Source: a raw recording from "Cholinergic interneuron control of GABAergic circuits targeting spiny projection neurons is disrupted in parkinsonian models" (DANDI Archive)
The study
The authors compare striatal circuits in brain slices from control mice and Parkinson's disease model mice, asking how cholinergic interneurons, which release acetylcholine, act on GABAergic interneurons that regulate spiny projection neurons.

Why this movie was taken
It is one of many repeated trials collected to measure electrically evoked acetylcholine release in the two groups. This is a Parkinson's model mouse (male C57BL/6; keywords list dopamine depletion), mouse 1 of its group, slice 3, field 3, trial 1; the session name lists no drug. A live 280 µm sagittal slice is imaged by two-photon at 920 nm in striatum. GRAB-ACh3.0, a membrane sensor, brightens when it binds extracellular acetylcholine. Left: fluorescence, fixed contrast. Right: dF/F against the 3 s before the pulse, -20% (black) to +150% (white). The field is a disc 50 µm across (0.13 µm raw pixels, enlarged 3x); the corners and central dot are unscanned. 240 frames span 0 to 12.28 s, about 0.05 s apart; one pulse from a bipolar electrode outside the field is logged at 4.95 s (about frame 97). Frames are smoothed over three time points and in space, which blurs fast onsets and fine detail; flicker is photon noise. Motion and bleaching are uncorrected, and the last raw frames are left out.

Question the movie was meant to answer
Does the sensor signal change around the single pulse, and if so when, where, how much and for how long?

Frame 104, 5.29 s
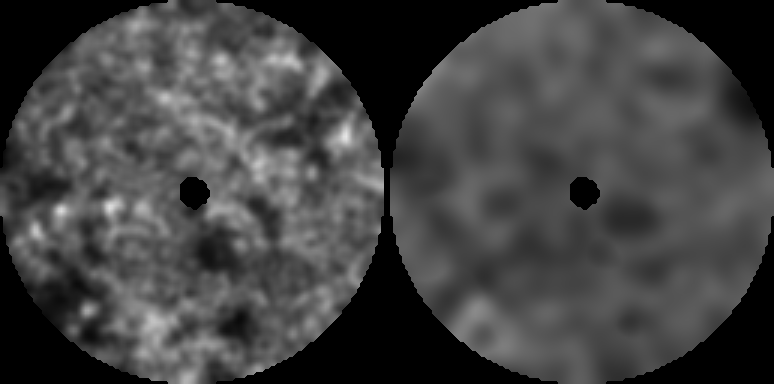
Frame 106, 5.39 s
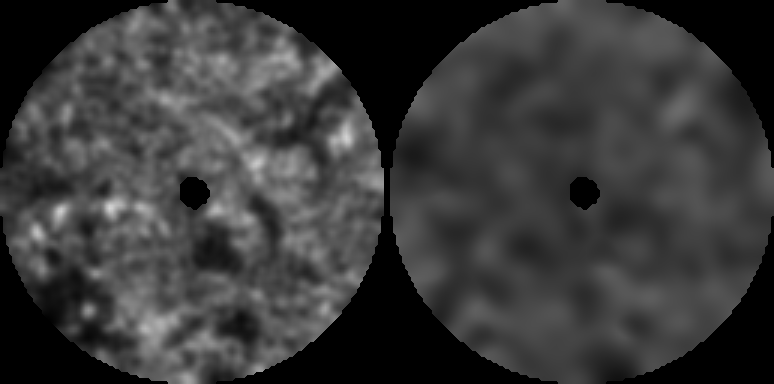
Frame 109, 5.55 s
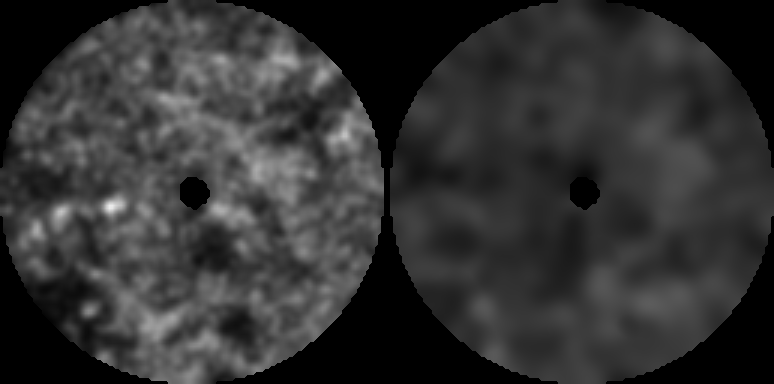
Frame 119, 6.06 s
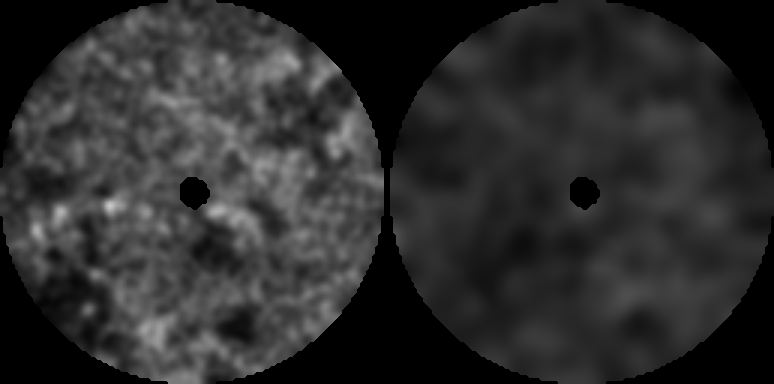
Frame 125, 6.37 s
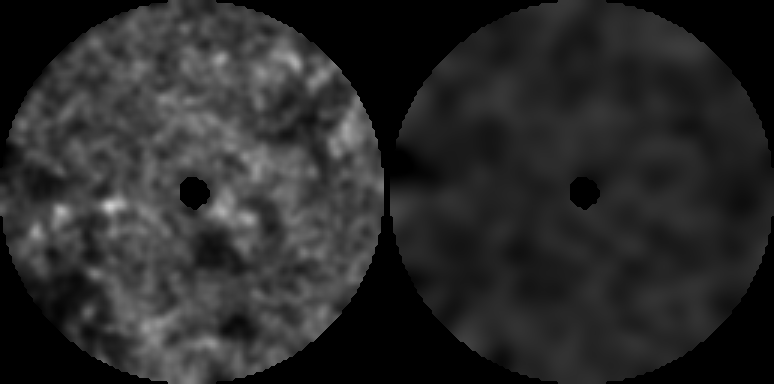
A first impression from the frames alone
Delayed second rise at a local site during decay of the evoked response. Seen: the site stops falling near 30-35% at 5.45-5.55 s, climbs again to nearly 50% at about 5.75-5.86 s, then falls to about 10% by 6.37 s, while the middle stays near 10%. Slow clearance alone cannot make a renewed rise. Inference: some axon branches fired or released again about 0.8 s after the pulse, by asynchronous release, a rebound spike of one interneuron, or a chance spontaneous spike.

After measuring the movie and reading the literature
Local acetylcholine patch outlasts the evoked flash
After one electrical pulse in a brain slice from a Parkinson's model mouse, most of the acetylcholine signal faded within half a second, but in one of six recordings one patch about 15 µm long stayed bright for about a second with a late hump, probably because nearby nerve fibres released more; whether the pulse caused it is untested.

Not testable here: recurrence in repeat trials of this field, event rates over many trials, any drug. So cause is untested.

One pulse brightened the acetylcholine sensor across the 50 µm field, which then faded. I asked whether a lower-right patch brightened a second time. It is one site, in 1 of 6 movies.

The patch is real. A 15 µm bar held about 29-39% dF/F between 5.3 and 6.0 s while the field fell to about 10%. Its local excess was 23.5 against a pre-pulse maximum of 8.1. Two foci lie 6-6.6 µm apart, in both panels. Drift was at most 0.1 raw pixel, local structure was stable, nothing saturated. Smoothing over three frames cannot make a 12-frame local hump, and no trials were averaged.

The literal 'second rise' is weaker. The averaged climb is 7%, equal to its null maximum, and a never-rising curve of any shape passes (p = 0.21). In a field-wide search for absolute rises this was not the top site. What fails is smooth decay: no sum of exponentials fits the bar (0 of 2,000) or either focus (0 of 500), while four comparison sites are fitted. The hump, 3.29 baseline SD, exceeds all 431 same-shaped placements in the other five movies, maximum 2.27. So a plateau or hump with a steep end is shown, a renewed climb is not. Saturable clearance is not excluded, and the excess already starts by 5.34 s.

Extra or prolonged local release is the best account, about 75%. Its trigger is open. The same field makes local events away from the pulse: one at 6.6-7.1 s, and a multi-focal one at 12.1-12.3 s reaching 63%, larger than the delayed patch. Spontaneous release is therefore a direct rival. None occurred in 4.8 s before the pulse, a hint of a link, but numbers are tiny and seen first. Build-up over about ten frames leans toward prolonged release; that is inference.

No other movie gave such a cluster (0 of 5), but a synthetic event was recovered in only three, and not in the control movie. No claim about disease follows.

The paper reports evoked responses returning within a few seconds, averages three trials per region, and compares amplitude; no local or delayed event appears in the passages or Fig. 7 caption. The nearest paper opened, PMC10611775, shows local single-interneuron and spontaneous dopamine events in slices and acetylcholine waves in vivo. What remains new is one unreplicated acetylcholine example: worth an aligned-trial check.

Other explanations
1. Slow or uneven local clearance with no new release (about 15%). For: excess starts by 5.34 s from the evoked decay; the right mid-field also decays slowly and is compatible with smooth decay (p = 0.16); a never-rising curve of any shape passes (p = 0.21). A saturable clearance could make a concave fall, and is not excluded. Against: no sum of exponentials fits (0 of 2,000); the sensor is not saturated at 30-40%, since the same site reached about 90%.
2. Photon noise (under 3% for the local excess; about 20% for a true re-rise as distinct from a plateau). Against the excess: 23.5 vs 8.1 pre-pulse. For, as to the re-rise: +7% equals its null maximum at a site picked post hoc.
3. Movement, focus shift, saturation, repeated frames (under 3%): shift at most 0.1 px, structure stable.
4. Processing (under 3%): 1-2-1 smoothing over three frames and about 0.5 µm blur can widen a signal but cannot make a 12-frame local hump; no averaging over trials, no projection; the ROI is not dim and the event is in the raw-contrast panel. Smoothing does make noise look smoother, so noise was taken from the same smoothed frames.
5. Non-acetylcholine brightness change (about 4%): no antagonist or dead sensor available; not excluded.
6. One interneuron spike versus asynchronous release: not separable. Build-up over about 10 frames, against 2-3 for the 12.2 s event, leans from one synchronous spike, but slow decay plus a brief pulse also fits (SSE 558 vs 1466).

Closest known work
Nearest opened: PMC10611775 (passages): ACh waves in mouse striatum in vivo with GRAB-ACh3.0 and iAChSnFR; in sagittal slices single cholinergic interneurons evoke local dopamine release at varying places, with occasional spontaneous dopamine events. Same: local, spontaneous or single-neuron-scale transmitter events. Differs: the slice signal is dopamine, and no delayed local ACh hump after an electrical pulse appears in the passages read. LEFT AS NEW: one observation of an ACh patch outlasting an electrically evoked response, with a late hump, n = 1.
PMC12711930 (opened, passages): uneven two-photon ACh signals in striatum of behaving mice, tiles of about 50 µm. Same: spatially uneven ACh. Differs: in vivo, tiles as large as this field, trial averages.
PMC8878708 (opened, passages): review and model predicting spatially specific ACh near release sites. Same: local ACh expected. Differs: simulation.
PMC13449880 (opened, passages): GRAB-ACh3.0 in mouse striatal slice, one-pulse responses fitted with single-phase decay. Same: preparation and sensor. Differs: average traces, no local hump in passages read.
PMC7547109 (abstract only): polysynaptic inhibition between cholinergic interneurons; not a test of this.

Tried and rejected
Residual-from-field rise statistic: nan maxima at masked pixels, and 'post' hits at frame 107 mostly mark dark cells that responded weakly, so not used. Field-wide search on absolute rise: target not the top site, and an unstimulated rise at frame 200 near the rim is larger (25.3 vs about 5 at sigma 5); that site is noisy and not counted as an event. Bounded two-exponential fit (0 of 400): some parameters hit bounds, so replaced by the unrestricted sum of exponentials. Right mid-field 'event' (z 8.1): compatible with smooth slow decay (p = 0.16), so not counted as release. Spread from focus A to B over about two frames: within noise. Parkinson specificity: one control movie, in which a synthetic event was not recovered, so no group claim. Clustering of events after the pulse: too few and seen first. The simulation noise comes from about 170 frames, so p-values below about 0.01 are approximate.

